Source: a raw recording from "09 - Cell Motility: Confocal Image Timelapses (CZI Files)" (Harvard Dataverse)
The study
Live cells carrying a constitutive red reporter were imaged hourly in hydrogels (3D culture inferred) to track motility. There are three conditions, Control, Stiff and CondMed (inferred: untreated, gel stiffening, conditioned medium), each with three gels and three fields per gel, in four sessions. Species, cell type, gel composition, treatment timing and dose, and the meaning of hour 0 are not stated.

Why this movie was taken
It is one routine recording of many, not chosen for what it shows: Stiff, gel 1, field 2, labelled 37-45 h (file clocks suggest about 2 h later). 9 frames, 1 h apart; 10x/0.30 confocal; 639 µm field, 1.07 µm/pixel. Left (grey): red reporter, maximum projection of 27 planes (nominal step 5.67 µm). Right: the same signal in red over brightfield (middle plane only), used to track gel drift. Contrast is fixed within the movie; the brightest parts saturate. Drift in xy and focus is uncorrected: motion shared by the whole field is gel or stage drift, and cells may brighten or fade by changing depth. Lack of red does not mean lack of reporter. Large round brightfield outlines are unidentified.

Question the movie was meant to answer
Do the labelled cells move or change shape over 8 h in this gel, beyond any motion shared by the whole field?

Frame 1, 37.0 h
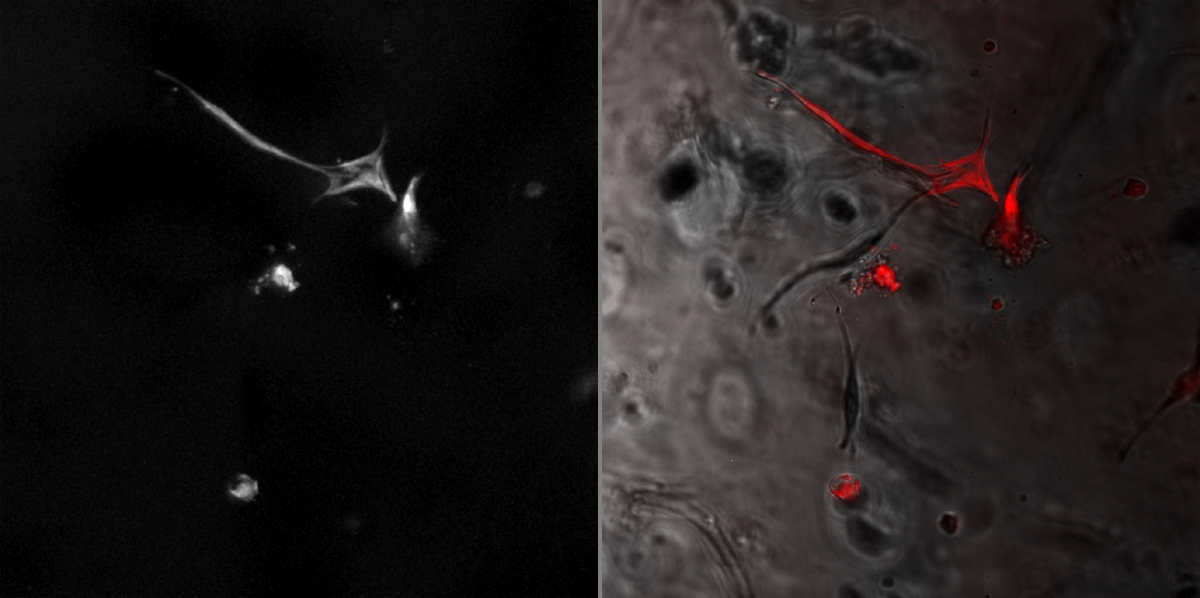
These cells live inside a hydrogel, probably surrounded by matrix on all sides. A mesenchymal-type cell in such a setting normally moves by pushing out actin-driven protrusions, gripping the matrix through adhesions, and pulling with actomyosin while its rear lets go. A stiffer gel gives firmer anchorage, which favours spreading and tension, but a denser mesh can also trap a cell unless it degrades or deforms the matrix. The recording asks whether cells in the stiffened condition travel or remodel over 8 h.

At this moment the population is mixed. One cell is well spread and polarised: its body is drawn into concave-edged points, and a single process about 200 µm long reaches away from it. Those edges suggest tension between anchored tips, and the streaks along them resemble stress fibres, though the reporter's target is not stated. Beside it, a second cell combines a bright tapered arm with a granular, blebbed base, so it may be retracting or dying. A compact cluster ringed by reporter-positive fragments is probably a dying cell or its debris, while a rounded cell farther off has no protrusions. Spindle-shaped cells with little or no red signal show that elongation is not unique to the bright cell. One frame cannot show whether any of them is moving.

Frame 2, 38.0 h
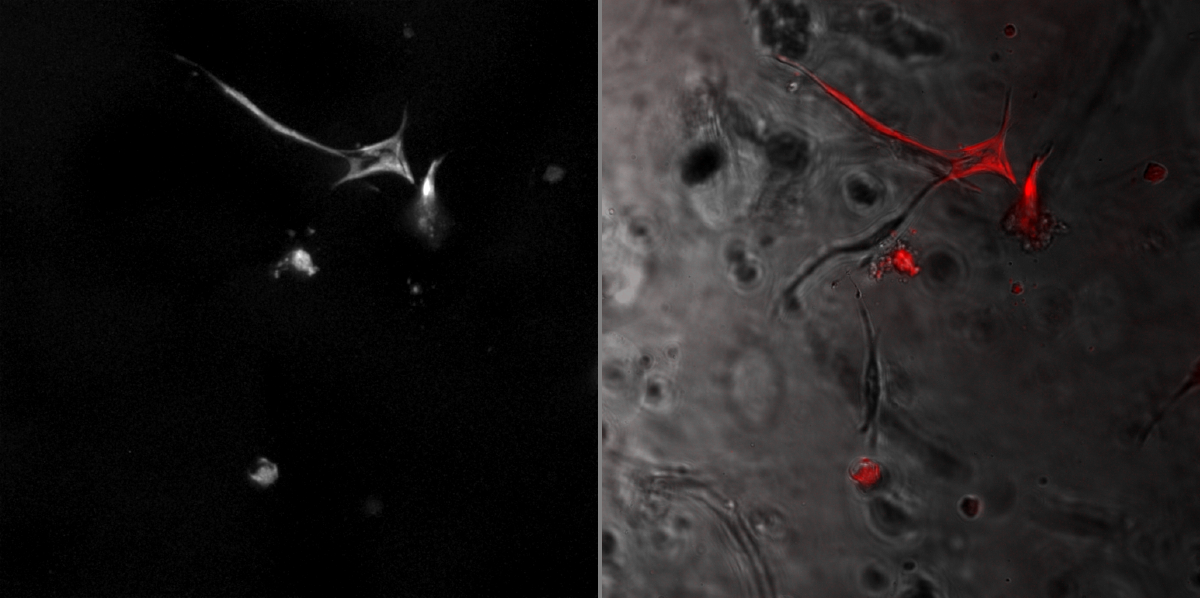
The spread cell is holding its shape rather than migrating. It and its neighbours, the debris and the unlabelled spindle cells have all shifted together by about 27 µm, so this is gel or stage drift. Relative to the rest of the field, its body stays put and the long process keeps its length and course. The corners remain drawn out with concave edges between them, as expected if the adhesions hold and contractile pull is balanced by the matrix. The tension itself is inferred from shape.

The tapered cell's reporter reaches several micrometres farther along its arm and now bends outward, which could be a small probing protrusion. However, the arm's brightfield outline hardly changes, and the spread cell's upper process and lower corner brighten in the same hour while the debris does not. A change of imaged depth therefore explains the longer arm at least as well. Its granular base has not visibly withdrawn, so this hour adds no support for retraction. The fragmented cluster keeps its arrangement, which fits inert debris better than an actively blebbing cell. The rounded cell has not spread.

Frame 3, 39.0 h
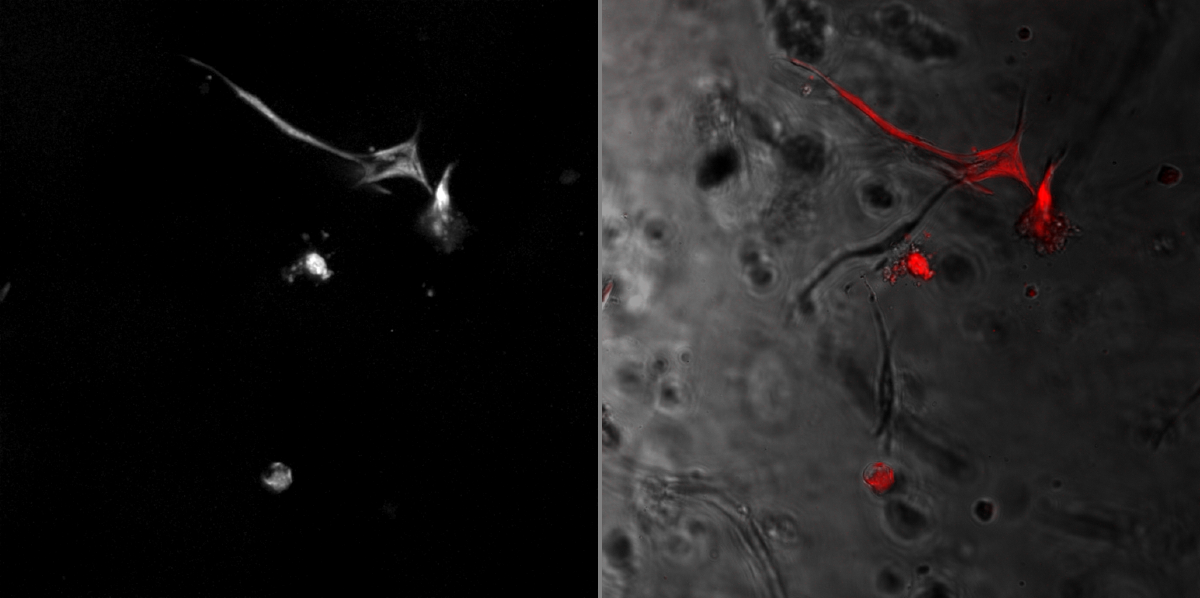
The spread cell is still holding its anchored shape and has not migrated. It, the debris, the rounded cell and the unlabelled spindle cells all moved together by roughly 16 µm, and the distances between them barely changed. Its long process and concave edges persist, consistent with lasting adhesions under balanced tension. The reporter fades along its short upper process and at its lower corner, but the upper process remains visible in brightfield, so it has not retracted. Meanwhile the short process beneath the body brightens. Loss on one side of the cell with gain on the other points to a shift in imaged depth. The dimming of faint round objects is weaker evidence, because other fields of the same session also lose signal this hour.

The same shift probably explains the tapered cell: its granular, blebbed base now shows more clearly, while the reporter at its arm tip is shorter and no longer flares outward. The arm's brightfield outline still reaches about as far, so the extension suggested last hour was probably a focus effect. The base has kept its size and position, without clear retraction or break-up. Neither the rounded cell nor the fragmented cluster shows new protrusions.

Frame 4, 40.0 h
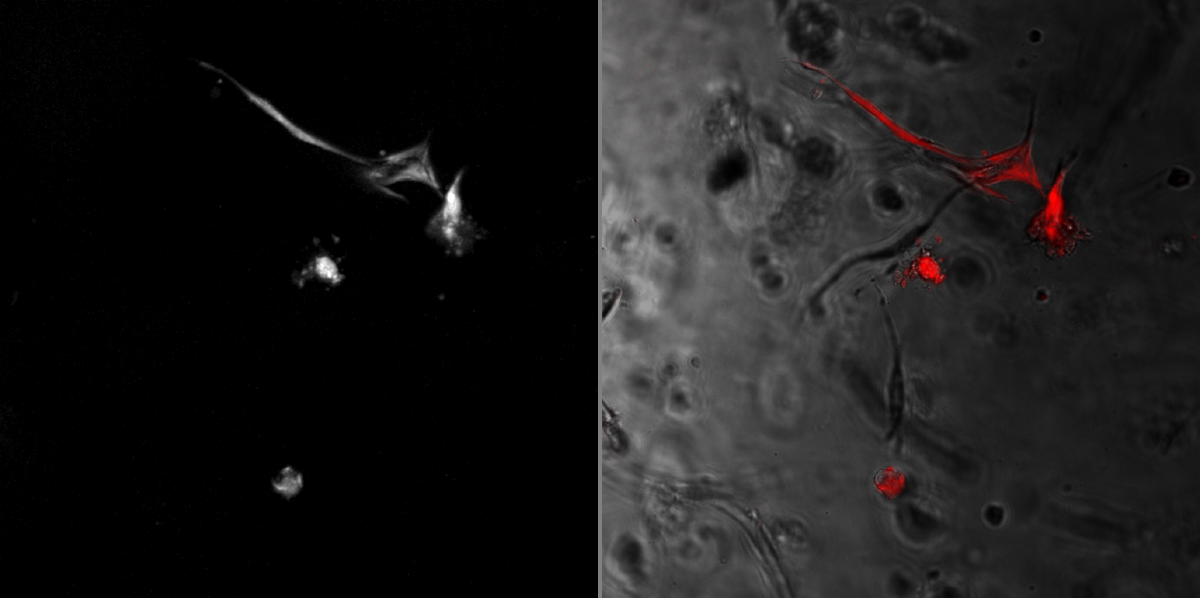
The spread cell remains anchored, with no net migration this hour. It shifts by roughly 12 µm together with the debris, the rounded cell and the unlabelled spindle cells, so the field is still drifting. Its long process and most of its concave edges keep their form, suggesting that adhesions hold and the cell is not releasing a rear. The exception is the corner nearest the unlabelled elongated cell. There the reporter that outlined a pointed tip and concave edge largely disappears, and signal starts to gather at the root of the short process under the body. Taken alone, this could be a withdrawing corner or reporter moving within the cell, but brightfield still shows the strands meeting at the same place. The short process also appears several micrometres longer, perhaps a small protrusion. Because the reporter also dims over the upper body and upper process while lower-lying parts brighten, a continuing depth shift is the simpler reading and could have revealed more of that process. Faint objects near the field's edges nearly vanish too, partly because signal falls across the whole session.

The tapered cell follows the same pattern: its arm dims, its base brightens, and the base resolves into more distinct granules and blebs. Its overall extent barely changes, so neither retraction nor progressive fragmentation is established. The persistent blebbing fits damage or death, but focus could sharpen it too.

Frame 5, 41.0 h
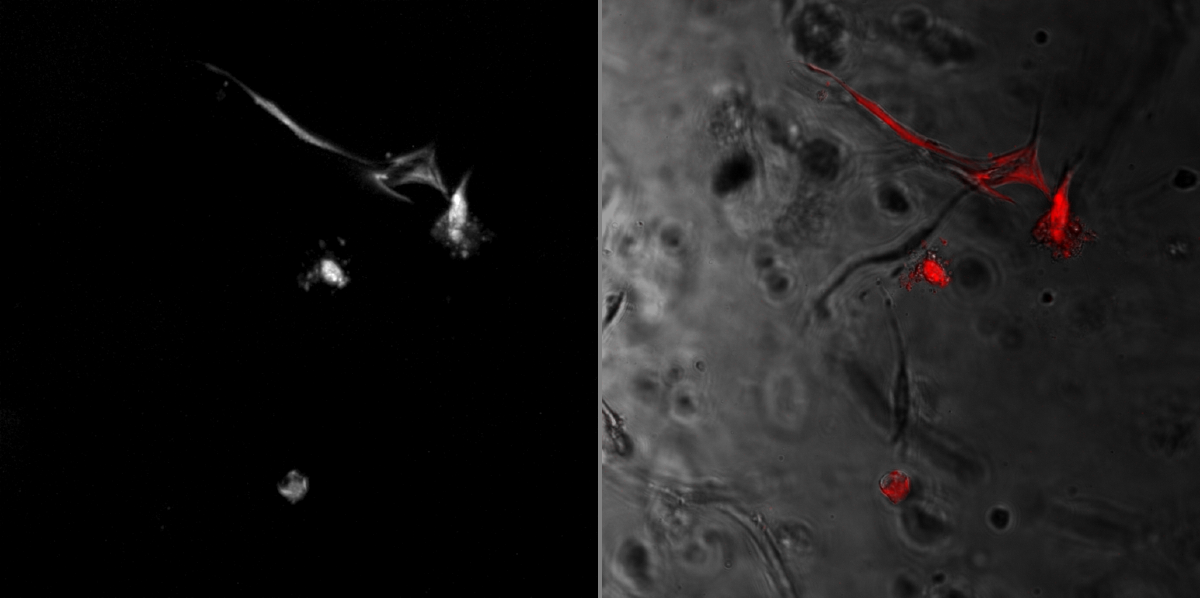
The spread cell is still anchored, and its possible new protrusion has not grown. The cell, the debris, the rounded cell and the unlabelled spindle cells shift together by about 7 µm, less than in earlier hours, so the drift is slowing. After allowing for that shift, the short process beneath the body keeps its length, while reporter brightens at its root and dims over the body and upper corner. The upper process is still visible in brightfield. This favours last hour's focus explanation over sustained outgrowth, although a brief extension that then stalled remains possible. The stable long process and concave edges fit lasting adhesions with pull balanced by the matrix.

The tapered cell also keeps its arm and overall extent. Reporter spreads more evenly along its core and the blebs look slightly more distinct, but no fragments have moved away. That suits a damaged or dying cell that is changing slowly, without establishing it. The rounded cell still shows no protrusions.

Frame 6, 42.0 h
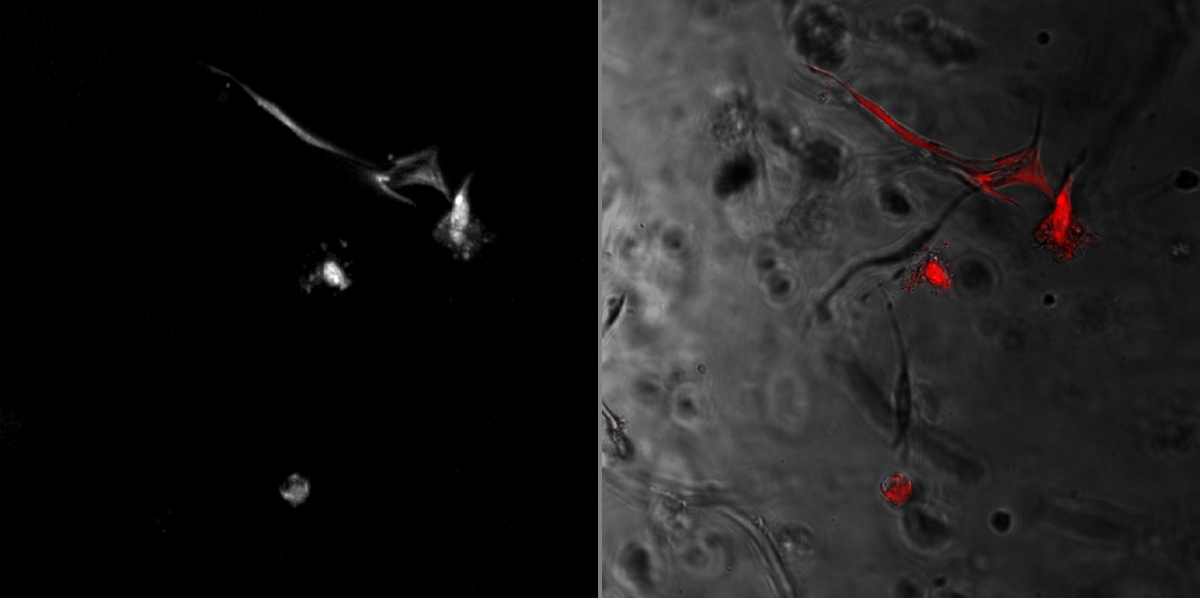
The spread cell is still anchored and neither migrates nor remodels visibly this hour. Shared drift has slowed to only about 2-4 µm, so small movements should be easier to notice, yet the cell's long process, concave edges and short lower process keep their lengths and positions relative to the debris, rounded cell and unlabelled spindle cells. The lower process has now kept its length for two hours, further weakening the case for sustained outgrowth. This stability fits long-lived adhesions with contractile pull matched by the matrix, although gel confinement or low protrusive activity could also keep the cell in place. Reporter dims slightly over the body and upper corner without a change in outline, so this is not evidence of retraction.

The tapered cell's blebs look slightly more distinct, but its arm and base keep their extent and no fragments disperse. Any damage is therefore not visibly progressing. The rounded cell remains unspread.

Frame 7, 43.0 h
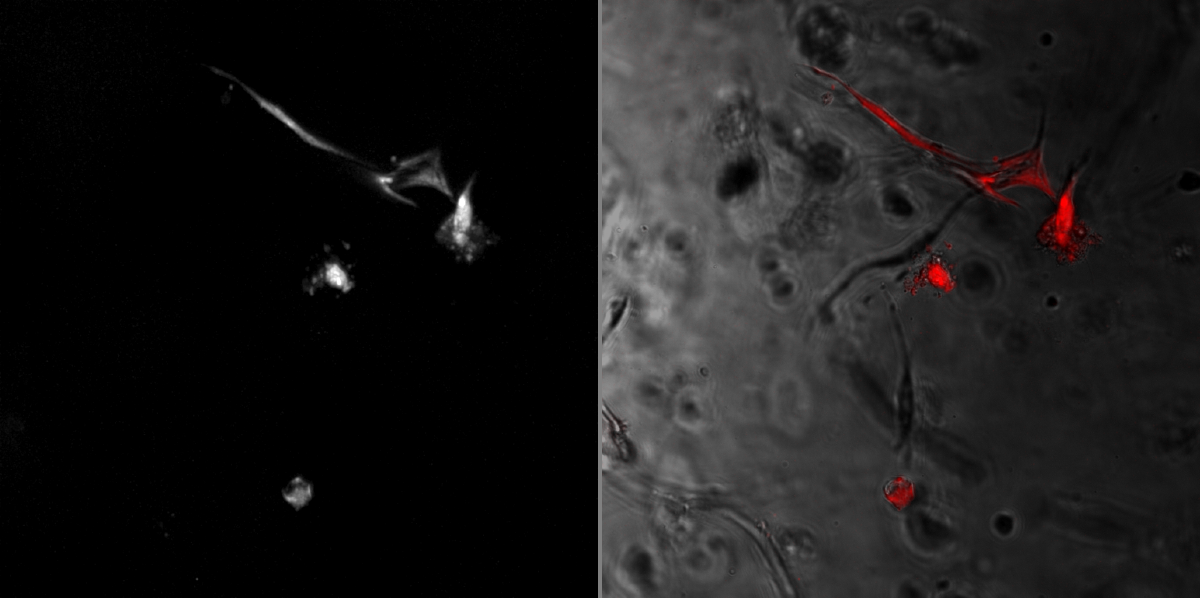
The spread cell remains anchored, with no migration or clear remodelling this hour. It moves only about 4 µm, in step with the debris and unlabelled spindle cells, so slow gel or stage drift accounts for the displacement. Its long process, remaining concave edges and short lower process keep their lengths. That lower process has now been stable for three hours, so any earlier outgrowth was not sustained. The reporter over the body and upper corner stops fading and recovers slightly, along with the debris and rounded cell, while the upper process persists in brightfield. A recovery shared with debris is a change in detected signal, not a response of the cell.

The tapered cell keeps its arm length and the spread of its blebs. An actively disintegrating cell would probably have rearranged or shed its blebs over these hours, so this one may be already dead or only slowly deteriorating. The rounded cell keeps the slightly angular outline of the previous hour and extends no process. It now lies about 6 µm farther from the debris than at 37 h. Other landmarks in the field have separated by similar amounts, so slight stretching or tilting of the gel could explain this without any crawling.

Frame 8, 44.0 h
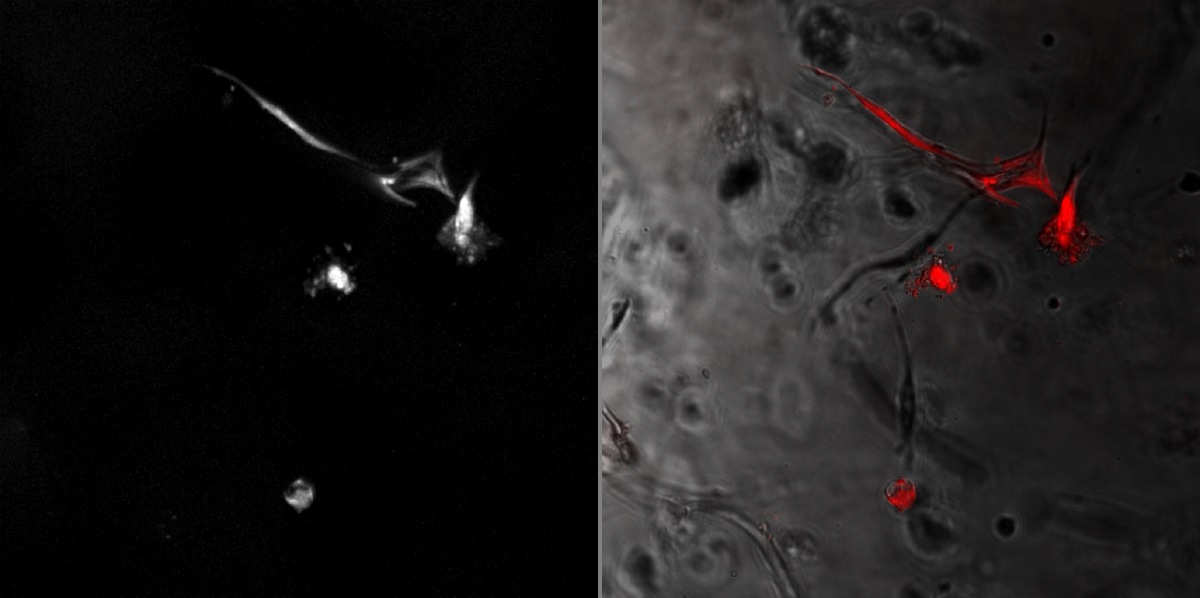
The spread cell stays anchored, with no migration or lasting change of shape this hour. It moves about 2-3 µm with the debris, the rounded cell and the unlabelled spindle cells, which is residual drift. Its concave edges and short lower process are unchanged, still consistent with stable adhesions or confinement by the gel. Reporter becomes visible a few micrometres farther along the thin tip of the long process and returns faintly to the upper process, but the fragmented cluster, the tapered cell and the background brighten too. Other fields of the session brighten over the same hour. A general gain in detected signal, perhaps with some change of depth, is therefore more likely than tip growth or new reporter synthesis.

The tapered cell keeps its arm and the same arrangement of blebs, with no fragments leaving, so any deterioration remains too slow to see. The rounded cell brightens but keeps the same slightly angular outline, with a bright core and a dim crescent beneath a bright cap. Because that outline neither grows nor sends out a process, it is not the start of spreading, and the cell probably has little effective grip on the matrix, though its viability is unknown.

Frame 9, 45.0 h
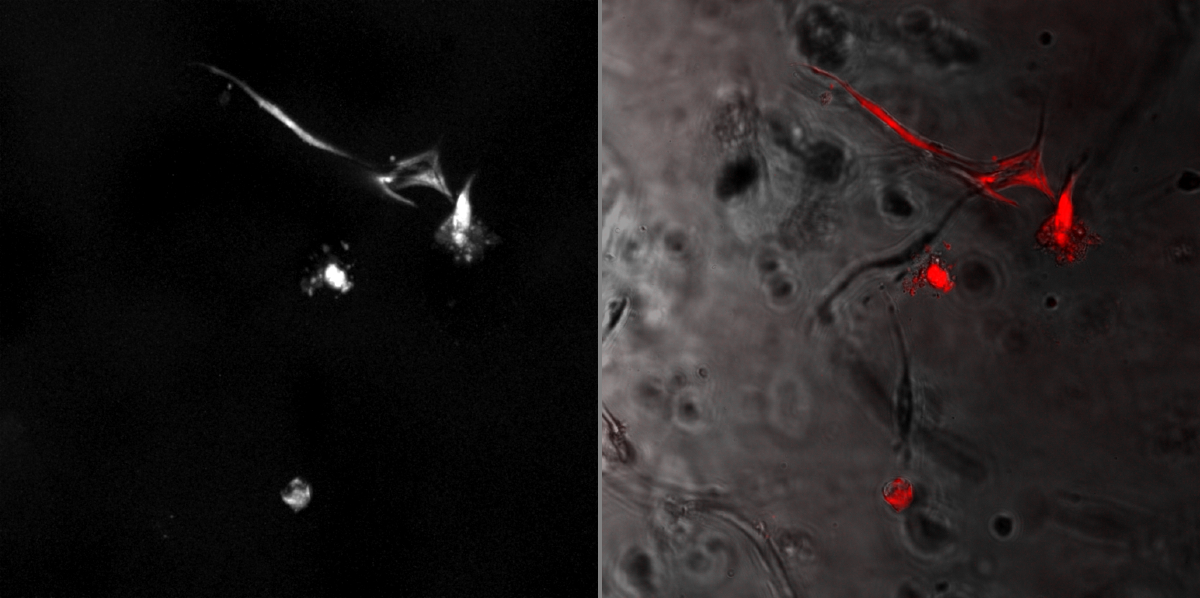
The spread cell ends the recording still anchored, with no net migration or lasting change of shape. It moves only about 3 µm this hour, together with the debris, rounded cell and unlabelled spindle cells, and this shared drift now runs partly back the way it came. A cell crawling on its own would not reverse in step with debris. Its long process, remaining concave edges and short lower process persist. Reporter shows slightly farther along the long tip and upper corner, but the debris, tapered cell and background brighten again, so this is more likely greater detected signal than outgrowth.

The tapered cell keeps its arm and bleb pattern, and the rounded cell keeps its slightly angular outline and extends no process.

Over 8 h, then, no labelled cell clearly travels beyond the shared drift. The spread cell probably has durable adhesions with balanced pull, or is confined by the mesh; the blebbed and rounded cells may simply be unhealthy. Hourly frames could miss brief protrusions, and this field alone cannot show that stiffening caused the immobility.

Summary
Cells in this gel can migrate only by anchoring protrusions, pulling with actomyosin and releasing the rear, in a matrix that offers both grip and confinement. The spread cell showed the signs of anchorage but not the rest of the cycle. From 37 to 45 h it kept its roughly 200 µm process and most of its concave-edged outline, probably through durable adhesions with balanced pull, or because the mesh confined it. The whole field shifted together by about 58 µm, nearly all before 41 h, and crept partly back in the last hour, so the gel or stage moved, not the cells individually. At 40 h the cell's lower corner lost its reporter outline and the process beneath it looked longer; that process did not keep growing, and its tip ends within about 4 µm of where it was at 37 h relative to the body. The tapered cell's blebs grew more distinct from 39 h without visibly shedding or retracting, and may mark damage or death. The rounded cell's outline became slightly angular by about 41 h, then stayed the same, and the cell never spread. The fragmented cluster behaved like inert debris.

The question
No labelled cell clearly travelled beyond the shared motion. The 37, 39 and 41 h frames show cells, debris and unlabelled spindle cells moving together; at 43 and 45 h drift is small and the spread cell's arrangement with its neighbours persists. The rounded cell ends about 6 µm farther from the debris, but brightfield landmarks separate by up to about 8 µm, so local stretching or tilt of the gel can account for it. Shape change is answered only partly. Large extension, retraction or spreading did not occur, but changes of a few micrometres cannot be separated from depth or signal changes, and hourly frames miss brief protrusions. Travel in depth is not measurable in a projection. Only one of the cells that stay in view looks convincingly healthy and spread; a dim labelled cell with a process lay at the field's edge and drifted mostly out of view by 39 h. This movie therefore says little about the population or about stiffening itself.

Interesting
1. The spread cell's reporter faded in its upper process, body and lower corner from 39 h, was lowest at 42 h and partly returned by 45 h, while the root of the lower process brightened throughout from 40 h. Two imaging effects probably explain most of this. Detected signal also dipped and recovered in the other fields of the session that were compared, and in two of them whole cells lost reporter while staying in place in brightfield, as expected if the imaged depth shifts. The tapered cell's arm and base changed oppositely in the same way. Real redistribution within the cell remains possible; confidence low. Inspect the individual planes and co-image an actin marker.

2. The spread cell's body appears to meet an unlabelled elongated cell and the tapered cell's arm throughout. Contacts could help hold it in place, or these could merely overlap in projection, or the unlabelled strand could be its own process. The labelled corner that pointed toward that strand until 39 h keeps the last option open. Confidence low to moderate. Use a membrane dye with finer optical sections, then sever a contact by laser.

3. The tapered cell keeps its arm and blebs for hours, which could mean slow death, or dead remains held by the gel. Damage is moderately likely; its stage is uncertain. Add viability and caspase dyes, and image every few minutes.

